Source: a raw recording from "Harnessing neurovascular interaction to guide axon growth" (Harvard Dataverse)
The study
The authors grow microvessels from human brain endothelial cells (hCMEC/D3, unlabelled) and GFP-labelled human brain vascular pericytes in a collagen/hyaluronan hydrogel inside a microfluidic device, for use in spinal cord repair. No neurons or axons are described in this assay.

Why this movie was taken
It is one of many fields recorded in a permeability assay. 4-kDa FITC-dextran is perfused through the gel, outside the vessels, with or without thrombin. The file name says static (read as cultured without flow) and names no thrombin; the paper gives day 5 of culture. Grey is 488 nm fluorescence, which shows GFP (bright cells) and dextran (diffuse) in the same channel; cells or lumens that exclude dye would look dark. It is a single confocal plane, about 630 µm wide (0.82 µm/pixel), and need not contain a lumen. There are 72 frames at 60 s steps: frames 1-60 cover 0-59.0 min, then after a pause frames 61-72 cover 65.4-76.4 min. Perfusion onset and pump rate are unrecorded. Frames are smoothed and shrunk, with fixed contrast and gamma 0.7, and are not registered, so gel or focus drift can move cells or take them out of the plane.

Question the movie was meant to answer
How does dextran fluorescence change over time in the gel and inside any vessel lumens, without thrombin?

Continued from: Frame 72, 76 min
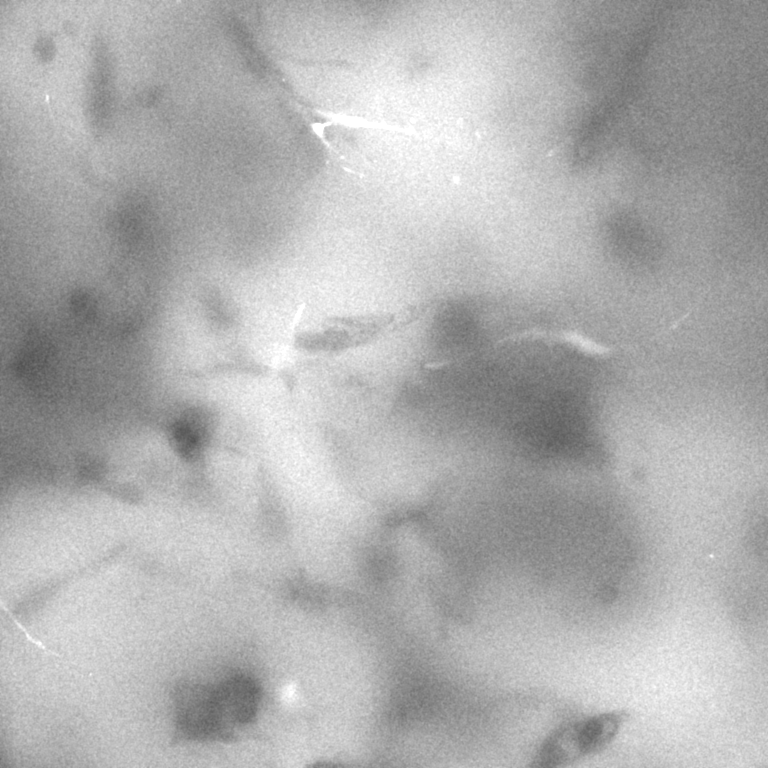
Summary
Times here follow the recording clock. Brain endothelial cells and GFP pericytes share a gel that takes up 4-kDa dextran from outside any vessels. At 0 min the gel is nearly dye-free and spread, branched pericytes dominate. Dextran enters fastest between about 6 and 10 min, first at the lower left, then slows gradually but is still rising by about 0.5% per minute at 59 min. The signal is about 6% higher after the pause and then flat from 65 to 76 min. Most of the matrix fills in parallel: the upper right keeps about half the signal of the gel near the brightest pericyte throughout, so shading or dense cells matter more there than slow diffusion.

As the gel fills, structures appear by excluding dye, including a lens-shaped cell beside the fan-shaped pericyte, thin strands and large blurred bodies. They lighten in step with the gel, and none fills abruptly. Pericyte bodies stay in place. Apart from an early shift of one process tip, changes in fine processes are within drift, focus change or frame-to-frame noise.

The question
Partly answered. For the gel, yes: fluorescence reaches about half its final level by 18 min, 80% by 40 min and 94% by 59 min, then is flat from 65 to 76 min. The sudden flattening falls within the pause, so a change in supply is as possible as equilibration. GFP sharing the channel and possible bleaching keep this approximate. For lumens, no: no lumen is proven. The large dark region below the central pericyte holds about 38% of the signal of the gel near the brightest pericyte from 13 to 76 min. Wide leakage or slow filling should have raised that fraction, but a solid cell or shading would look the same, and out-of-plane dye could explain its brightness. One field without a thrombin comparison cannot show how tight the barrier is.

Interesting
1. The central pericyte's swollen tip ends about 14 µm nearer its body by 7 min, then holds. The bulb dims to about a third while the shaft does not, and over half the move comes in one minute, so the tip probably left the plane. Brief retraction or gel deformation as perfusion begins remains possible. Confidence is moderate. Z-stacks with gel-bound beads, with and without perfusion, would separate these.

2. GFP filaments run along dye-excluding structures in two places: the brightest pericyte's upper process lies along a dark strand, visible within the first 10 min, and a faint GFP thread at 0–3 min follows the lower edge of the lens-shaped cell. These could be pericyte processes in contact with endothelial extensions, or dim pericyte cytoplasm itself excluding dextran. The alignment is fairly certain, the identity is not. CD31 staining and a pericyte membrane label would tell.

3. At the lower right, a dark oval lies within a paler, dark-outlined body, with steady contrast from 13 to 76 min. It may be a thick nucleus within thin cytoplasm, or a small dye-containing vessel with a nucleus at its wall. Dye entering through a damaged membrane is less likely, since the paler part does not gain on the gel, unless it entered early. Confidence in any is low. Z-stacks with CD31, a nuclear stain and a viability dye would decide.

